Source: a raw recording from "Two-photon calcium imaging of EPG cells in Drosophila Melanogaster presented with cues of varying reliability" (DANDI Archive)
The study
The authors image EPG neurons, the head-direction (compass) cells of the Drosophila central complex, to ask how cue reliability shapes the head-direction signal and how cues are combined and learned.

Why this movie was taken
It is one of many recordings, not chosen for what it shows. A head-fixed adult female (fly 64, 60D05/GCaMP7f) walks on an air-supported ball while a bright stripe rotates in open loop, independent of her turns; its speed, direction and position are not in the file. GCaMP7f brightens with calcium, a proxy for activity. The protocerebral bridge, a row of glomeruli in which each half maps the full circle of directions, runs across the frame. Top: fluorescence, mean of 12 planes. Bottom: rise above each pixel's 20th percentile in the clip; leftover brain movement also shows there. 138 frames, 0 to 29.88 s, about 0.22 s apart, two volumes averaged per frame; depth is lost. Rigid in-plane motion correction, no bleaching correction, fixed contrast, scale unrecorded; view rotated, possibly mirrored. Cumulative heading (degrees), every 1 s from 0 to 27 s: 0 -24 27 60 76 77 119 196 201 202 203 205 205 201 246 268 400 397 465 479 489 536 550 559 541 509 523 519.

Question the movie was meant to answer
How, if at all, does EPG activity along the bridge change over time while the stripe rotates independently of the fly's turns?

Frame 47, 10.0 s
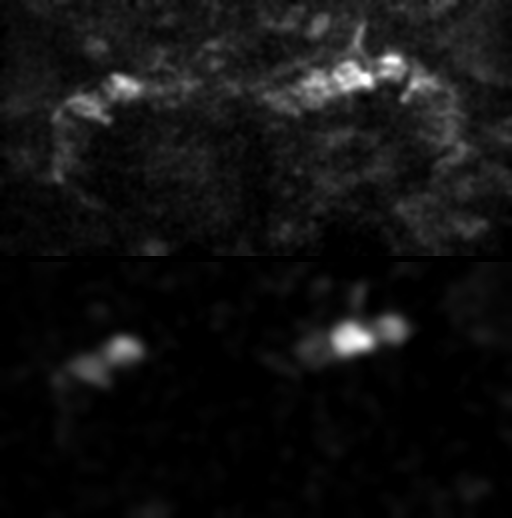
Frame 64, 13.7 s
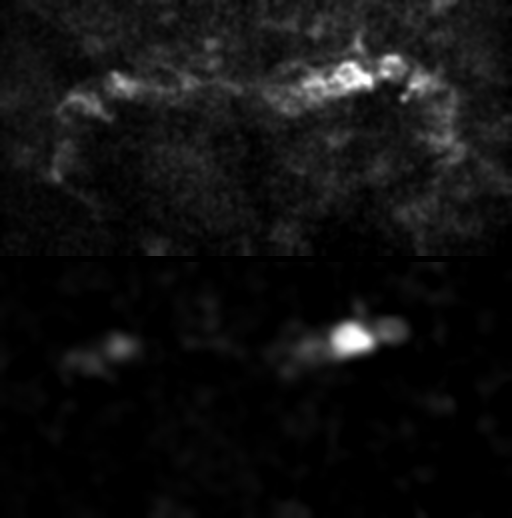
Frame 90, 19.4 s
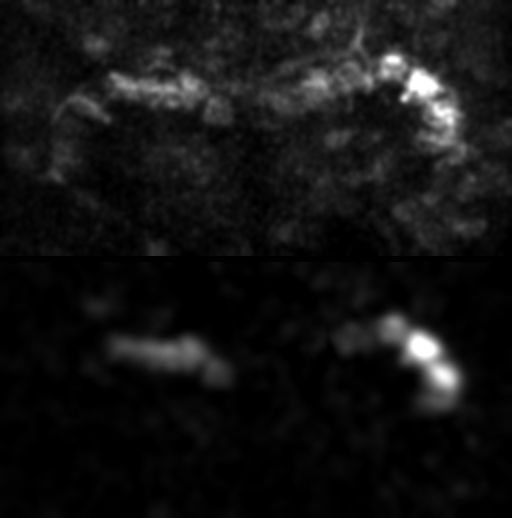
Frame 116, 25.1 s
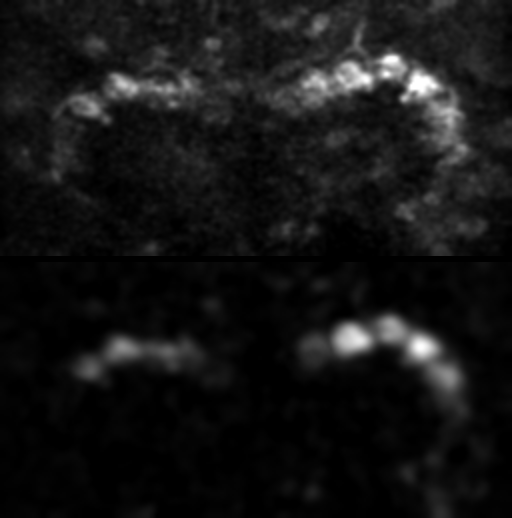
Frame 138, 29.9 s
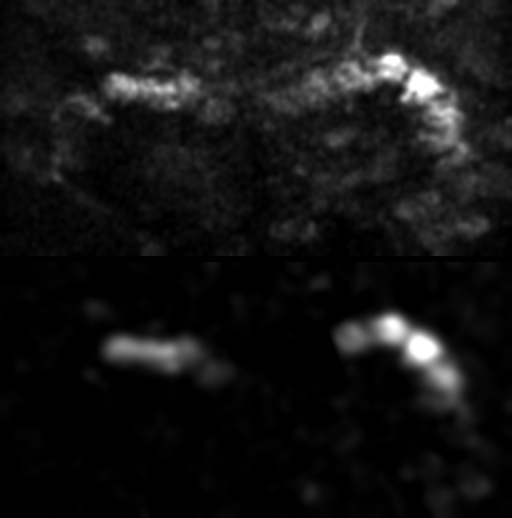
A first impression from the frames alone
Two activity patches appear to converge through the region between them during late handoffs. Seen: at 24.6 s activity sits in the second glomerulus and separately in the lateral limb, with the bend nearly dark. By 25.1 s the medial patch has stepped forward to the third glomerulus, while activity on the limb side has moved back to the bend and upper limb, with the fourth glomerulus lit between them. By 25.5 s only the third and fourth are strong. A similar sequence runs from 28.1 to 29.0 s. A bump simply leaving the limb would not re-light the bend behind it, and slow GCaMP7f decay cannot produce a rise. Inference: the ring may briefly hold two competing positions (the old heading and the newly driven visual one) that merge across the gap before inhibition selects one.

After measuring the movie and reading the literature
Compass activity briefly backtracks while jumping between directions
In two of eight jumps made while a stripe rotated around one fly, compass-cell activity first lit a spot beyond the place where it would settle and then stepped back to it; the first case is clear, the second weaker, and the cause is untested.

First, what could not be tested. Stripe position is absent, frames average two volumes and 12 planes, and I fitted no one- and two-peak models. So the mechanism, two competing positions that merge, is untested. What follows rests on 2 of 8 handoffs in one fly.

A fly's compass is a ring of neurons with, usually, one patch of activity. In the bridge the ring is unrolled twice, so a lateral and a medial patch in one half can together be one wide bump.

At frame 114 the right half is lit at its third position and, separately, at the limb; positions 4-6 are nearly dark. One frame later the bend has risen from .23 to .73 and the upper limb from .33 to .59, while the limb tip falls. By frame 117 positions 4 and 5 dominate and the bend is falling. L5 and L6 in the other half follow; L7 does not. The last handoff (frames 131-135) is slower, with the bend ahead of position 4. The bend then rises a second time as the normal sweep arrives.

Averaging a single jump does not explain event 1: a mix of profiles before and after leaves +.37 at the bend and +.34 at the upper limb, against at most .23 and .11 in four control handoffs. Event 2 is weaker, +.21 to +.27 and +.18 to +.21, so its bend value only just passes the controls. Background structure and landmarks do not step.

Parts of the reader's account fail. The medial step from third to fourth position happens in 8 of 8 cycles at nearly fixed intervals, so it is stripe-locked, not convergence. Deconvolved, the medial patch in event 1 is off when the far side comes on. A backward centroid is not specific, as two ordinary handoffs show it, and total activity was not raised before event 1. What stays special is strong relighting of bend and upper limb, 2 of 8.

My reading is a stripe-driven jump in which leftover limb activity pulls the new bump before it settles (about 0.45). A single wide bump flipping over is the main rival (about 0.33) and is not excluded. Heading reversed at event 1, but bump and heading showed no consistent relation.

By eye, 0 of 5 other movies show the strict form; my detector failed its positive control, so this is no measured absence. The same fly at 180 deg/s shows broad one-frame fills at two jumps.

I could not see the paper's Extended Data Fig. 7; its analysis fits one peak per frame. The nearest paper I opened finds mouse compass resets without secondary bumps. Fly jump and flow are known to me from papers I could not open, so I call this a new case of a known kind.

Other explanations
1. One wide bump (R8-R1-R2-R3 contiguous on the ring) flips to the opposite side with broad drive or a brief lapse of inhibition (about 0.33). For: in event 2 these positions are all above .6; broad fills occur at same-fly jumps at 180 deg/s. Against: at the other handoffs R4 leads R6, and in event 2 R6 leads R4. Not excluded.

2. Self-motion pushes limb activity back (about 0.12). For: heading reverses at 23-25 s (559, 541, 509). Against: no consistent sign between heading and bump velocity across 5 movies; no heading at event 2.

3. Averaging two volumes across one direct jump (about 0.04). Against: event 1 exceeds any mix of old and settled profiles, and relighting spans 2-3 frames. Weaker for event 2.

4. Depth or in-plane motion (about 0.04). Against: L5-L6 rise with R6, no background step. Single planes not available; L7 disagrees with R7.

5. Calcium decay alone (about 0.02). Against: R6, R7, L5 and L6 rise.

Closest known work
Nearest opened: PMC10060160 (passages). Mouse thalamic head-direction cells reset by continuous rotation through intermediate angles 'without the appearance of secondary bumps'. Same: how a compass moves to a new heading. Differs: mouse, slower resets. Left as new: 2 fly handoffs with a short backtracking intermediate.

PMC12321575 (opened in part): same data; the bump follows or ignores cue shifts, described by one-peak fits; no frame-by-frame account of jumps found.

PMC11365315 (opened, passages): ring model that averages small cue conflicts and goes winner-take-all for large ones. Simulation only.

Kim et al. 2017 Science (cited in the source; not found, not opened): from memory, the fly bump jumps or flows depending on distance; a lead, probably the closest kind.

Not openable: PMC4704792, PMC7753972, PMC8115876. PMC4670205 opened for a word search, no match.

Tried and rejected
- Blends of neighbouring frames and of old with settled profile: do not explain event 1; explain event 2 less well than event 1 is excluded.
- Motion and brightness: no step.
- Decay alone: rejected, ROIs rise.
- Medial step as special: rejected, 8 of 8 cycles.
- Centroid retreat as a specific marker: rejected, also at handoffs 81 and 98.
- Raised summed activity as a common precondition: rejected, absent before event 1.
- Two-peak frame counts: main 8, others 7, 3, 6, 3, 0; main frames include ordinary handoffs 11 and 98, so not specific.
- Flip detector with both-sides score: failed its positive control.
- Heading versus bump velocity: no consistent relation.
- First motion script crashed; rerun as a check.

